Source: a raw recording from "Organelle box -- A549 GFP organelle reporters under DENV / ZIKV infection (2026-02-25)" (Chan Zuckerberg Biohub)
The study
Live A549 human lung adenocarcinoma cells, each well carrying one GFP-tagged organelle marker, were imaged in 3D every 6 hours on a spinning-disk confocal in two uninfected wells, a Dengue-virus well and a Zika-virus well.

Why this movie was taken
It is one field of many in a systematic collection of organelle reporters with and without infection, not chosen for any event. This is an uninfected control, well A1. Left panel: GFP-tagged EDC4, a marker for P-bodies, as a maximum projection that may not span the cells' whole depth, reduced in size and shown with gamma 0.7; the brightest parts can saturate. Right panel: label-free phase of the same field, one plane, reconstructed from brightfield. Scale 0.352 µm per pixel. Only 4 frames, at 0, 6, 12 and 18 h after the first frame; cells can move, divide or detach unseen between frames. Contrast is fixed; bleaching, drift and focus are not corrected. No virus was added to this well; filming began a few hours after virus was added to the infected wells.

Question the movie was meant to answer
Without infection, how do the EDC4-GFP signal and the cells' number, shape and arrangement look over 18 h, as a baseline for the infected wells?

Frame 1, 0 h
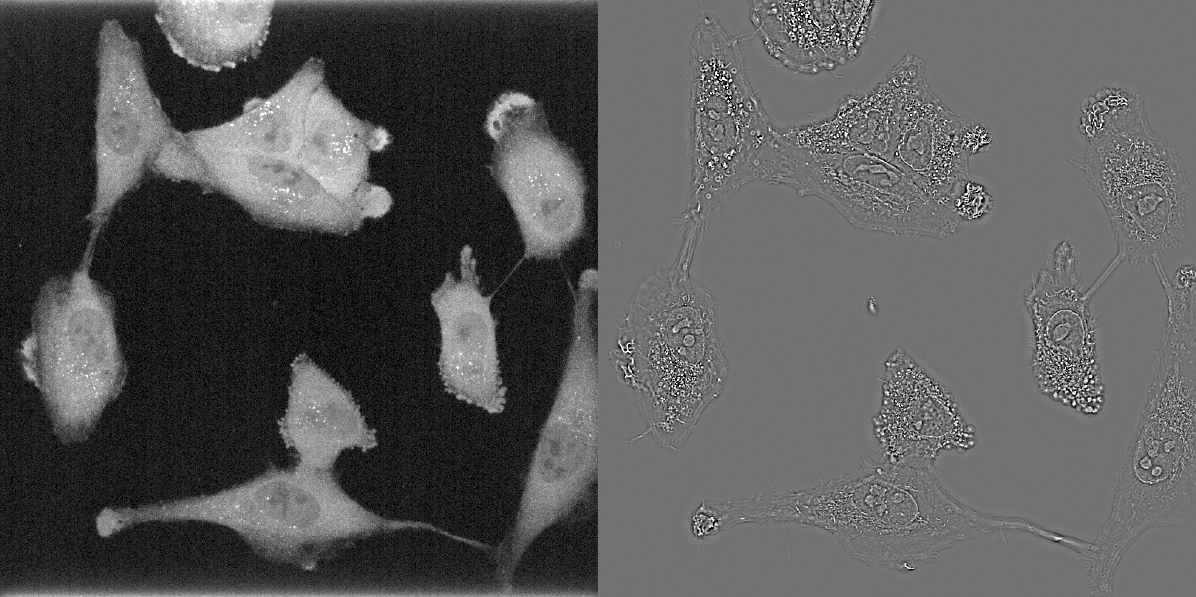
These A549 cells carry EDC4-GFP, which reports the cytoplasmic machinery that retires mRNA. EDC4 is a scaffold that links the decapping enzyme DCP2 to its activator DCP1A. Once the cap is removed, XRN1 degrades the transcript from its 5′ end. Most of these proteins exchange between a soluble cytoplasmic pool and P-bodies, although DCP2 does so little (PMC3534667). P-bodies are condensates of RNA and protein that grow or shrink with the supply of untranslated mRNA. Other work shows flavivirus RNA stalling XRN1 (PMC3968743) and P-bodies being altered during infection, so this virus-free well shows how much they vary on their own.

At the start, most EDC4 appears dispersed through the cytoplasm, with small bright puncta, probably P-bodies, in many cells. They gather beside the nuclei in the three tightly joined cells and scatter more widely in others, so P-body content already differs between neighbours. Nucleoli stand out as dark patches; the haze over the nuclei may partly be cytoplasmic signal caught in the projection.

About eleven cells share a sparse field, spread and interphase-like, with intact nuclei and no obvious mitotic figures. Several reach neighbours through thin processes, perhaps retraction fibres or remnants of division. Some carry rounded, granular, blebbed ends, which could reflect retracting edges or mild stress, but not virus.

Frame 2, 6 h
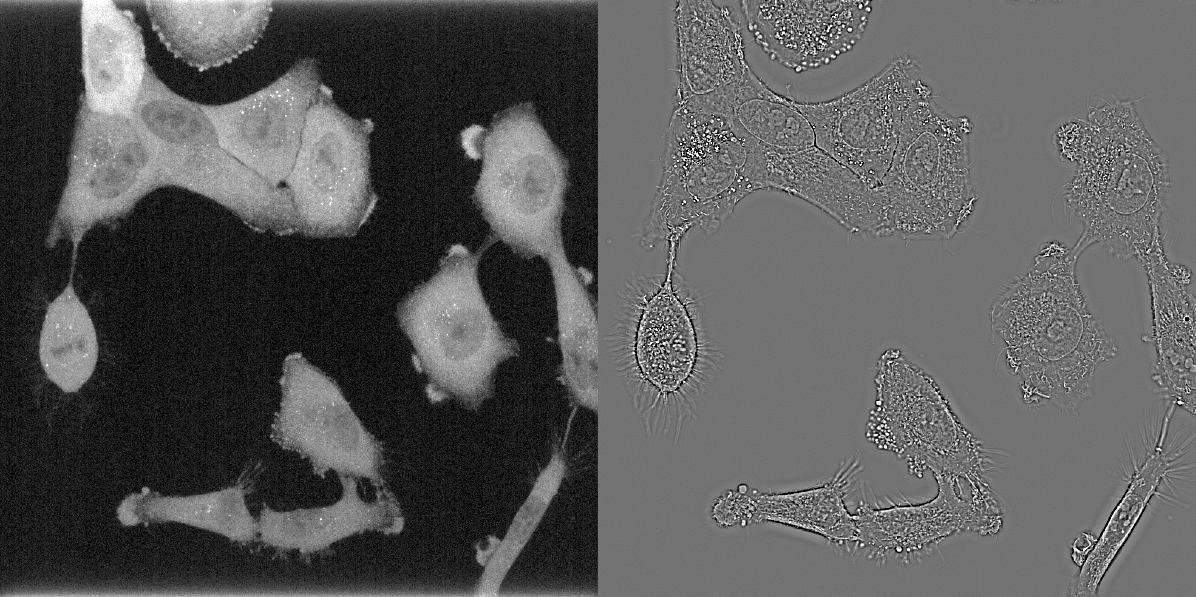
The uninfected cells are cycling and remodelling while their P-bodies become sparser. Across the field, bright EDC4-GFP puncta per cell area fall to about half, while the level of dispersed EDC4-GFP is unchanged. That argues against bleaching and suggests that EDC4 left visible condensates, perhaps as cells recovered from handling, though focus could contribute. Cells differ: the upper of the two right-hand cells loses most of its puncta, while the smaller one below it flattens, sheds most of its blebbed fringe and keeps about as many, now near its nucleus. Its recovery favours edge dynamics over lasting stress.

The lower-left cell, flat at 0 h, has drawn in to a spindle-shaped oval ringed by retraction fibres. A dark bar crosses its middle where a nucleus had been, most likely a metaphase plate excluding EDC4-GFP. It keeps several bright puncta, fewer than at 0 h. P-bodies are reported to disperse at mitotic entry in U2OS cells (PMC3534667), so here the loss looks incomplete.

The long cell at the bottom has given way to two narrow cells meeting at a cleft, probably daughters still re-spreading, though the division itself was missed. The slender cell at the lower right could be another daughter or an arrival. A much brighter cell beside the upper cluster probably moved in, showing how widely reporter level varies.

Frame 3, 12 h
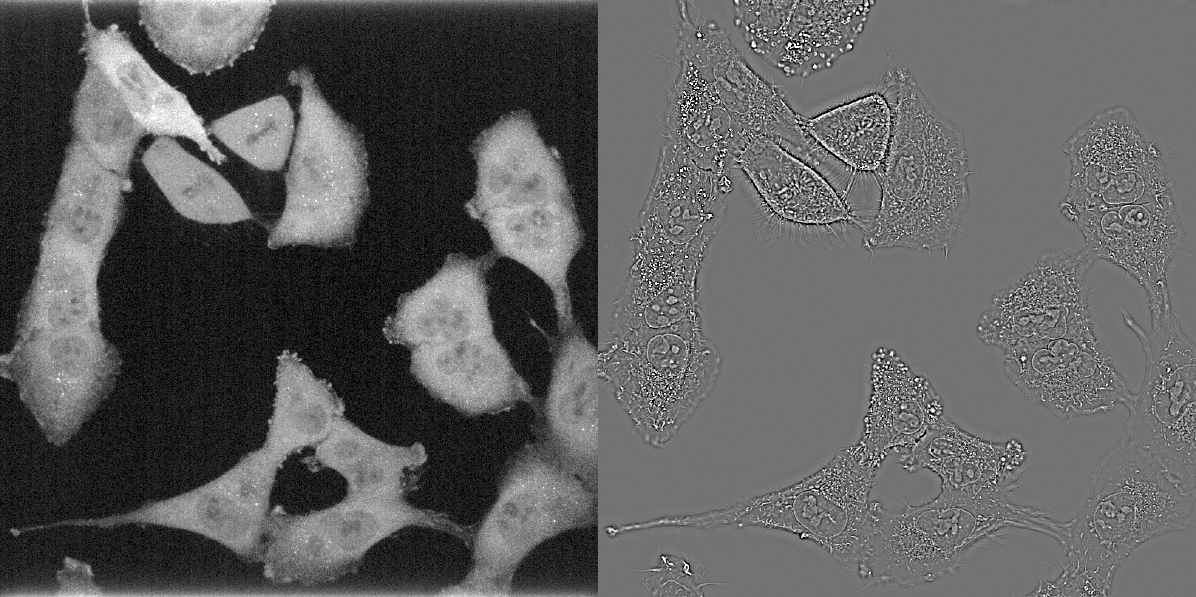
The uninfected population is in a burst of proliferation, growing from about 14 to roughly 20 visible cells, some perhaps arrivals. The two cells on the right, each with one nucleus at 6 h, have given way to two pairs of similar nuclei. A thin border already runs between the upper pair, so these are most likely daughters; the lower pair shows only a notch, so a binucleate cell remains possible. The lower-left metaphase cell is gone, and flat cells in a column of four occupy its place. The lower two, with similar nuclei back to back, are probably its daughters. The upper two share the vesicle-rich cytoplasm of the single cell that stood above and are divided by a border, so that cell probably divided too. The group at the bottom has also gone from three cells to a ring of four, by division or arrival, and the slender lower-right cell has apparently spread.

In the upper cluster, two cells have drawn in, opening gaps between neighbours, with retraction fibres clear around one. Each carries a dark bar excluding EDC4-GFP, most likely a metaphase plate, crisper in the upper cell.

The upper mitotic cell still holds a few distinct puncta, the lower one only faint ones, so P-body disassembly in mitosis looks variable and often partial. In several column cells, puncta cluster beside nuclei, consistent with P-bodies being retained or rebuilt after division.

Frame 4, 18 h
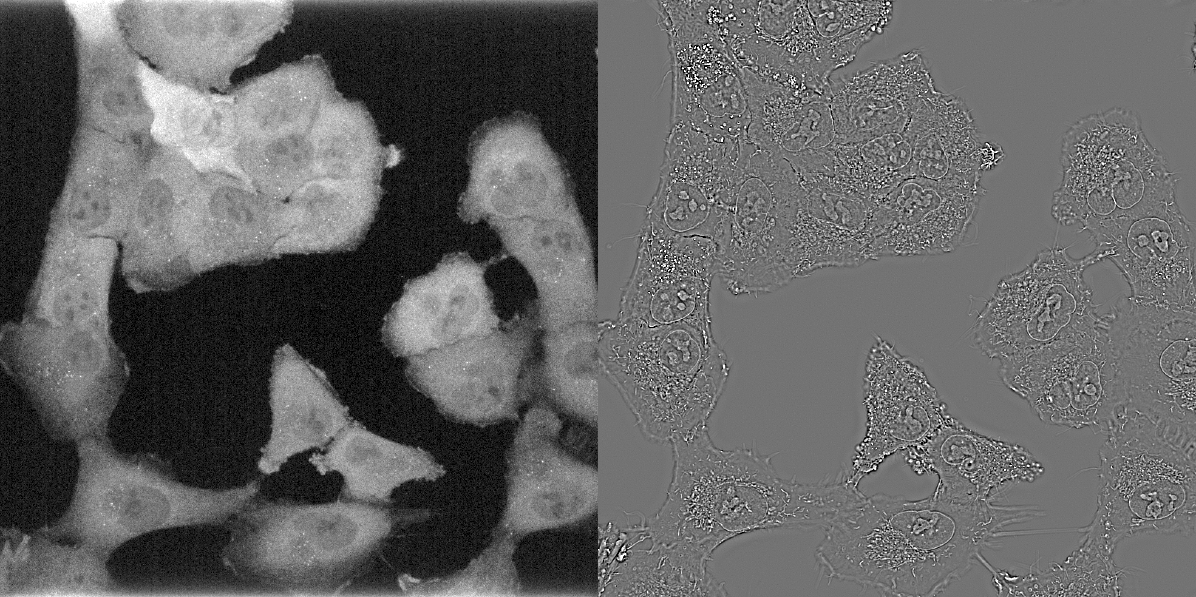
The two mitotic cells of the upper cluster have most likely completed division. Flat interphase cells with nucleoli occupy their place, and six nuclei lie where those two cells and their spread neighbour were. Two divisions account for four, so the neighbour may also have divided, or cells moved in. Their re-spreading has closed the gaps into a cohesive island, with a much brighter cell wedged inside. A second very bright cell, perhaps its sister, lies at the field's upper edge, and the large mass at that edge has spread down to meet the island and shows two nuclei. Small puncta persist in several probable daughters, so P-bodies survive or re-form after mitosis while most EDC4 stays dispersed.

The lower right-hand pair is now separated by a clear border, which favours two daughters over the binucleate cell left open earlier. The lower one's weaker EDC4-GFP may reflect thinner spreading or unequal inheritance.

The bottom ring is opening as its left cell drops its long tail and meets the left column, and the lowest cell trails retraction fibres.

About 25 cells are visible, with no clear mitotic figure, and cells now cover about half the field against just over a quarter at 0 h. The uninfected baseline is thus growth and motility, with sparse, variable P-bodies.

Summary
EDC4 scaffolds the mRNA decapping machinery, most of which moves between a soluble cytoplasmic pool and P-bodies. Throughout this uninfected movie most EDC4-GFP stayed dispersed, with sparse bright puncta, probably P-bodies, that differed between neighbouring cells and became sparser, mainly in the first 6 h.

At 0 h about eleven spread interphase cells shared the field, and puncta were clearest beside the nuclei of the upper cluster. By 6 h one cell on the left had drawn in around a probable metaphase plate, leaving retraction fibres, and the long bottom cell had probably divided. Between 6 and 12 h two right-hand cells each gave way to a probable daughter pair, a column of four flat cells replaced the mitotic cell and the one above it, and the bottom group gained a cell. At 12 h two upper cells were probably in metaphase, still with puncta, faint in one. By 18 h flat cells filled their place, the upper island had closed, and about 25 cells were visible. Division, re-spreading and migration into the field probably all contributed. No cell was seen to die.

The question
The movie answers this largely, for one field. Visible cells rose from about eleven to about 25, their cover grew from about 28% to 49% of the field, and scattered cells became contacting groups (compare 0 and 18 h). Shape varied widely through division and migration, with mitotic cells at 6 and 12 h, and blebbed ends were fewer by 18 h. EDC4-GFP was mainly cytoplasmic in every frame, and its typical level in cells stayed nearly steady. Puncta density fell by about half from 0 to 6 h and to roughly a third or less by 18 h. Two other uninfected fields with enough puncta to count, one in each well, also declined, and so did single Dengue and Zika fields over the first 6 h, so an early fall alone should not be read as a virus effect. Absolute P-body number is less certain, because the projection may miss depth and focus is uncorrected. One field cannot define the well's variation.

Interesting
1. The 6 h mitotic cell stayed elongated, with its plate crosswise, and probable daughters were stacked along its former long axis at 12 h. Adhesion or shape may orient the spindle, as edge retraction does in other cells (PMC4910015). Moderately sure of the orientation, less of the lineage. Test: image DNA and tubulin every few minutes, on micropatterns.

2. Puncta remained in cells at probable metaphase (several bright at 6 h; a few distinct in one cell and only faint ones in the other at 12 h), although P-body markers including EDC4 (Hedls) are reported to disperse in mitotic U2OS cells (PMC3534667). Some may persist, or EDC4 overexpression may stabilise them. Fairly sure of the puncta, unsure of their identity. Test: co-stain DCP1A and DDX6 in endogenously tagged and untagged cells.

3. Puncta density halved within 6 h while dispersed EDC4-GFP held steady. Bleaching is therefore an unlikely cause, and crowding can hardly explain a fall in a field still so sparse. P-bodies may shrink as cells recover from handling, but focus or cell thickness could contribute. Fairly sure of the fall, unsure of the cause. Test: count puncta per cell volume in full stacks, with unexposed wells fixed at matched times after plating or medium change, at different seeding densities.

